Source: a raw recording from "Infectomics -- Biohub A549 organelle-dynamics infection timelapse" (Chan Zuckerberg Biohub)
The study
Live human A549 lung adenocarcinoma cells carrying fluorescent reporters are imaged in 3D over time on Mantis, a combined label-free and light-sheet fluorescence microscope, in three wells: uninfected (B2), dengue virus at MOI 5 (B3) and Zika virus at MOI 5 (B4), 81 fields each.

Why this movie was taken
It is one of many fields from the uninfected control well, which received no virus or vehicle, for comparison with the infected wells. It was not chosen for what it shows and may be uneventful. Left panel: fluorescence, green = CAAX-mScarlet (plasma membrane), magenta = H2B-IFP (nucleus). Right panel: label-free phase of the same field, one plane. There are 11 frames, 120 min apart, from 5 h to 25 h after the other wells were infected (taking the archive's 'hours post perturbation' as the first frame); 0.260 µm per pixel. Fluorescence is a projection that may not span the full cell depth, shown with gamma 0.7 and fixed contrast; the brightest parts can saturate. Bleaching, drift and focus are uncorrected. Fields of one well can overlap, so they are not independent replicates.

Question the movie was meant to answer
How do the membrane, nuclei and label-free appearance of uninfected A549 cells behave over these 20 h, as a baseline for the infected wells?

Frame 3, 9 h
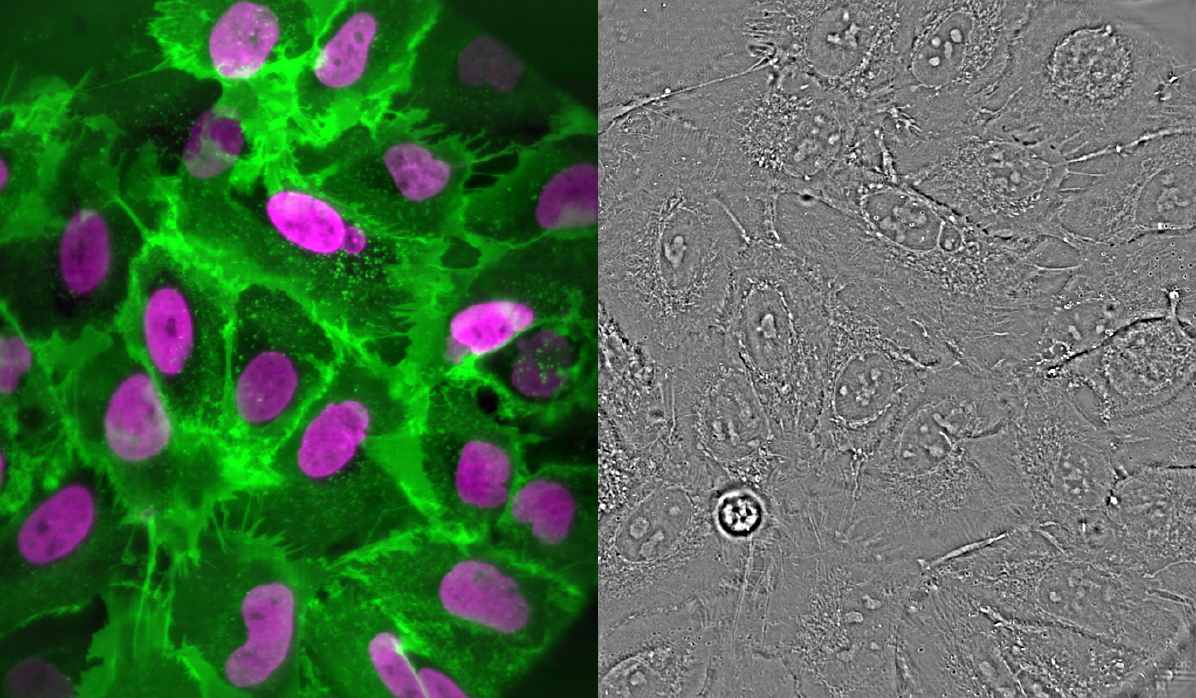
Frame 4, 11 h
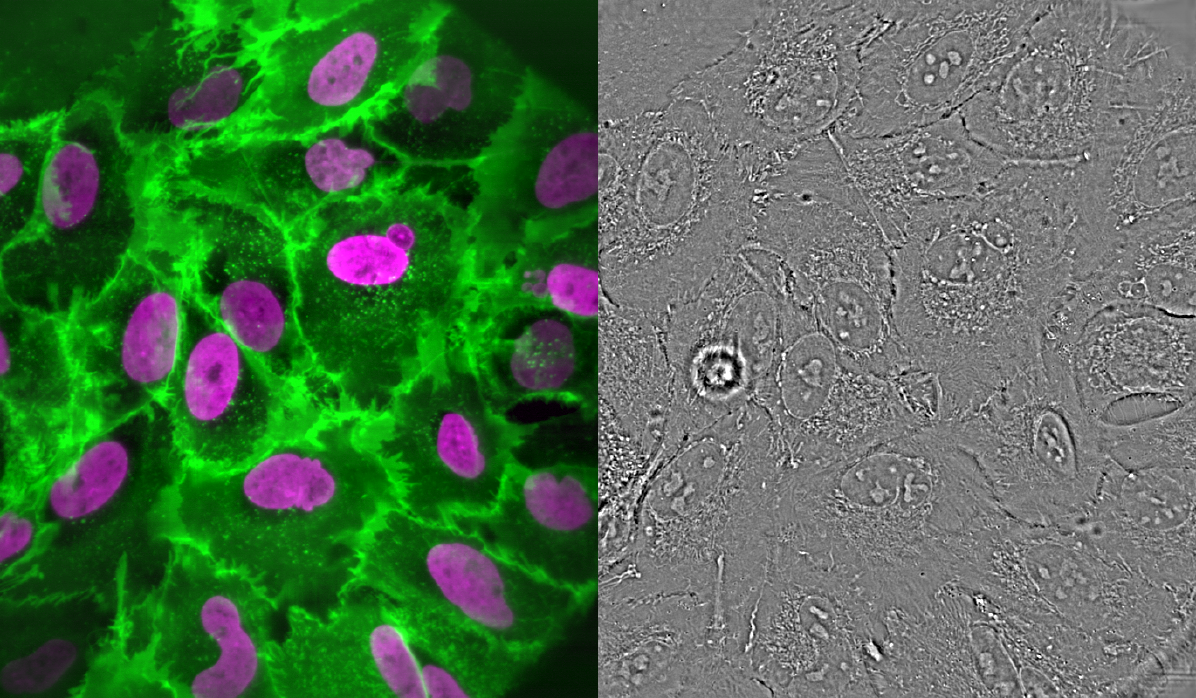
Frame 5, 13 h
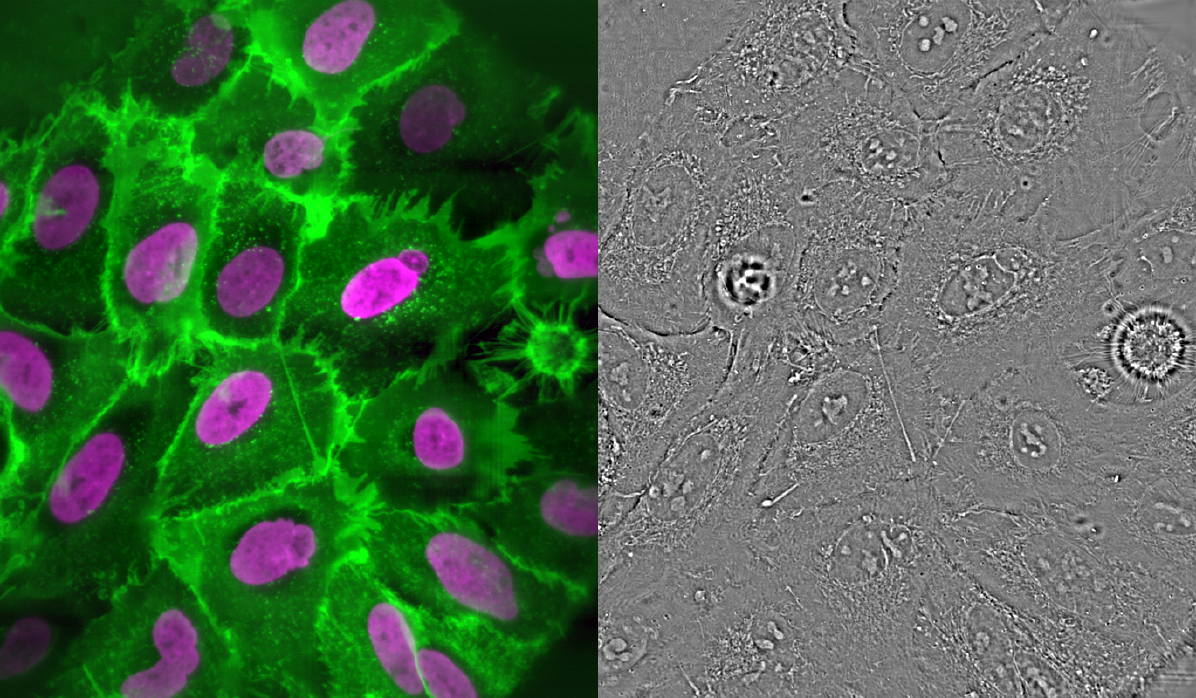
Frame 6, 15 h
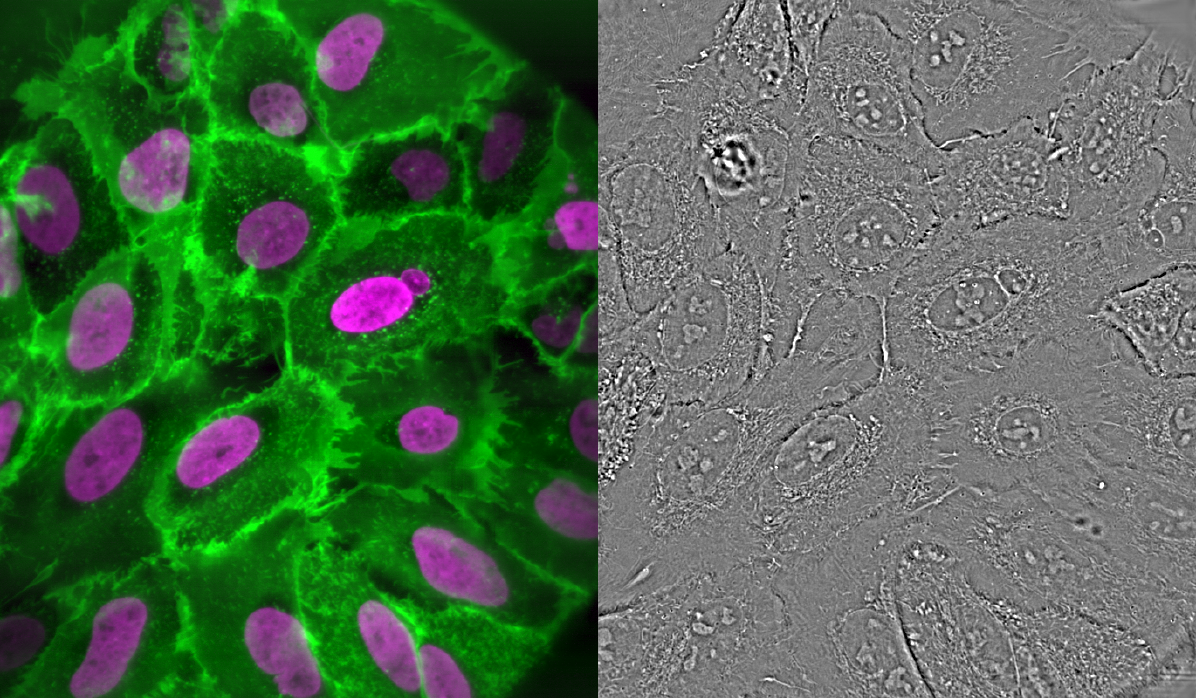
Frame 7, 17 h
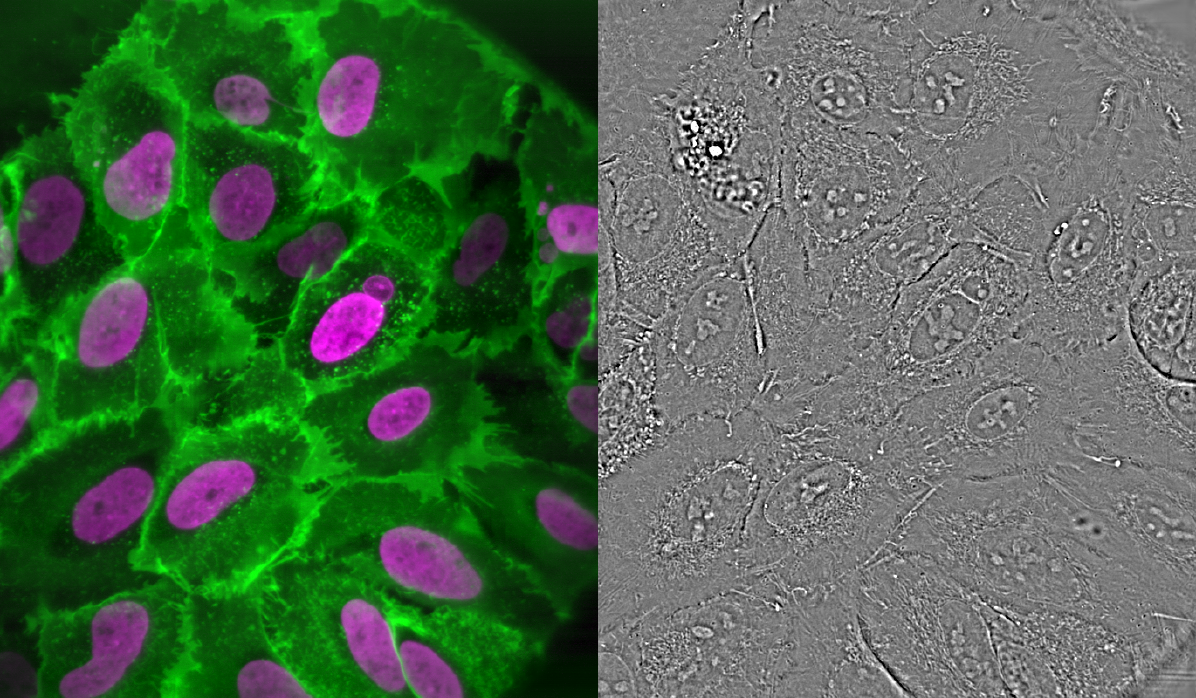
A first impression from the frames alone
Thread length may follow the nucleus reversing direction, so shortening need not mean the chromatin bridge broke. Frames: the nucleus travels away from the right-hand side while the thread is long (9-15 h), then moves back toward that side from 17 to 25 h, partly with a general shift of neighbours. The thread shortens to a nub during this return, then re-extends at 23-25 h, still on the same side, with the nucleus drawn into a taper toward it. Known from other cells: chromatin bridges can persist into interphase and bear tension. Inference: besides breakage and recoil, the bridge may have slackened, curled out of depth and come under load again, or a broken stub may remain anchored in a membrane tether. A tapered nucleus suggests the far end is held by something.

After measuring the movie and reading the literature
Chromatin thread's visible length does not track nucleus
In one uninfected lung cancer cell, a thin DNA thread trailing from the nucleus appeared to shrink, return, shrink to a nub and grow out again, mostly out of step with the nucleus's change of direction, and these projected images cannot settle whether the thread ever broke.

The decisive tests could not be run: the full-depth stack and the field holding the sister nucleus are not available here. What follows is 1 thread in 1 uninfected A549 cell.

At 7 h two facing nuclei sit close together with a short H2B line between them, and at 9 h a thread runs from one to the field edge. A bridge left by division is the natural reading, though mitosis was not filmed and the putative sister is dimmer and cut by the edge. The thread is mostly well above membrane bleed-through; the 9 h segment and the faint outer tail at 15 h are weaker.

The first reader linked visible length to the nucleus reversing direction. The reversal survives a rough correction by neighbours. Length runs at least 38, 36, 8.9, 41, at least 12, 9.1, 2.8, 6.0 and 15.0 um from 9 to 25 h. Shortening at 17-21 h does accompany the return, as the reader said. Overall only 2 of 8 intervals fit, 5 go against (2 with censored lengths) and 1 is neutral; rho is 0.17, p 0.69. Regrowth occurred while the nucleus still moved toward the thread side, with the tip moving faster, so a fixed anchor is disfavoured. Tapering did not increase during regrowth.

The reader's caution about breakage holds for another reason. Of two large drops, one was undone: the thread was short at 13 h and long at 15 h. The other is partly hidden by a neighbour's nucleus. The projection may not span the cell, so apparent shortening, and apparent regrowth, could come from depth, stretching or rotation. A two-hour interval hides the steps between.

I still favour a severed bridge, about 55%, against about 35% for an intact bridge partly unseen. The acute bend at 15 h resembles bends that Umbreit et al. (PMC7347108) saw before breakage, with lifetimes near 10 h. From 19 h the thread ends in open view, and no distal piece was found at 17-25 h. Higher signal per length late on suits a relaxed stub, but it was also high at 13 h and is inflated by nuclear glare. When a break happened, or what caused it, is untested.

By eye, 2 of 5 other movies contain nuclear threads, one uninfected and one dengue; none shows the whole sequence. What might be new is regrowth of a stub from nub to 15 um, which I did not find in the passages read. It is one event, and a pulling force on it is inference only.

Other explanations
1. Bridge still intact, distal part stretched below detection, hidden or outside the projected depth: about 35%. For: 13 h loss and 15 h return; nuclear integrated signal itself varies 0.49-1.00 million between frames, so sampling or brightness is not constant (although it was not low at 13 h); at 25 h the thread reaches a membrane junction. Against: no distal trace in five frames, 17-25 h, one of them partly hidden.
2. Not a sister bridge (other extruded chromatin, or unrelated thread at 15 h): about 8%. The sister is never followed.
3. CAAX bleed-through: about 2% for the whole thread; not excluded for the faintest f6 tail.
Across 1 and the severed case:
- Slack from nucleus reversal: fits 17-21 h (2 intervals) but not the earlier drops or the regrowth. About 15% that it explains most of the length change.
- Fixed anchor at the tip during regrowth: disfavoured; drift-corrected axial tip motion was +51 and +40 px against nucleus +42 and +7. A moving anchor or rotation into view is untested. The f9 tip is uncertain because of blur.
Virus is not needed: this well was uninfected.

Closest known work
Nearest: PMC7347108 (Umbreit 2020; opened, checks, text only). Same: bridges lasting into interphase, median lifetime about 10 h, acute bends and taut/slack segments, broken stubs. Differs: induced bridges, GFP-BAF. Left as possibly new: regrowth of a visible stub from nub to 15 um; not described in the passages read, and not proven here.
PMC8505897 (opened): BAF signal not compromised by stretching; fiber retraction after breakage in mitosis. Differs: CRISPR-induced, mainly mitotic.
PMC12528419 (opened): bridged nuclei are distorted under tension; 'broken' means a DAPI gap over 2 um. Differs: cytokinesis, no nucleus reversal in passages read.
PMC2851613 (opened): HeLa H2B-GFP, bridges give micronuclei and buds. Differs: replication stress emphasis; no thread regrowth in passages read.
PMC13193222 (abstract only): DNA transfer through nanotubes; no evidence of it here.

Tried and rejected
Not runnable: full-depth stack, neighbouring field, minute-interval imaging, BAF or lamin. Rejected: field drift as sole cause of reversal (rough); bleed-through for the main thread, with f3 and the f6 outer tail weaker. Not supported: length follows reversal (2 of 8 intervals). Inconclusive: thread signal as a test of breakage, because of nuclear glare and the high value at 13 h. Distal thread sought with green subtraction at f5, f7, f8, f10, f11 and not found, while the same display shows it at f6; f9 checked only without subtraction. Sister not found; a small bright nucleus near the top right at 25 h is an unproven candidate. Phase did not resolve the thread reliably. Other movies screened by eye only.
Changed from the first draft: severing lowered from 65 to 55% and its 15-17 h timing withdrawn; 'intact to 15 h' withdrawn; bleed-through statement narrowed.

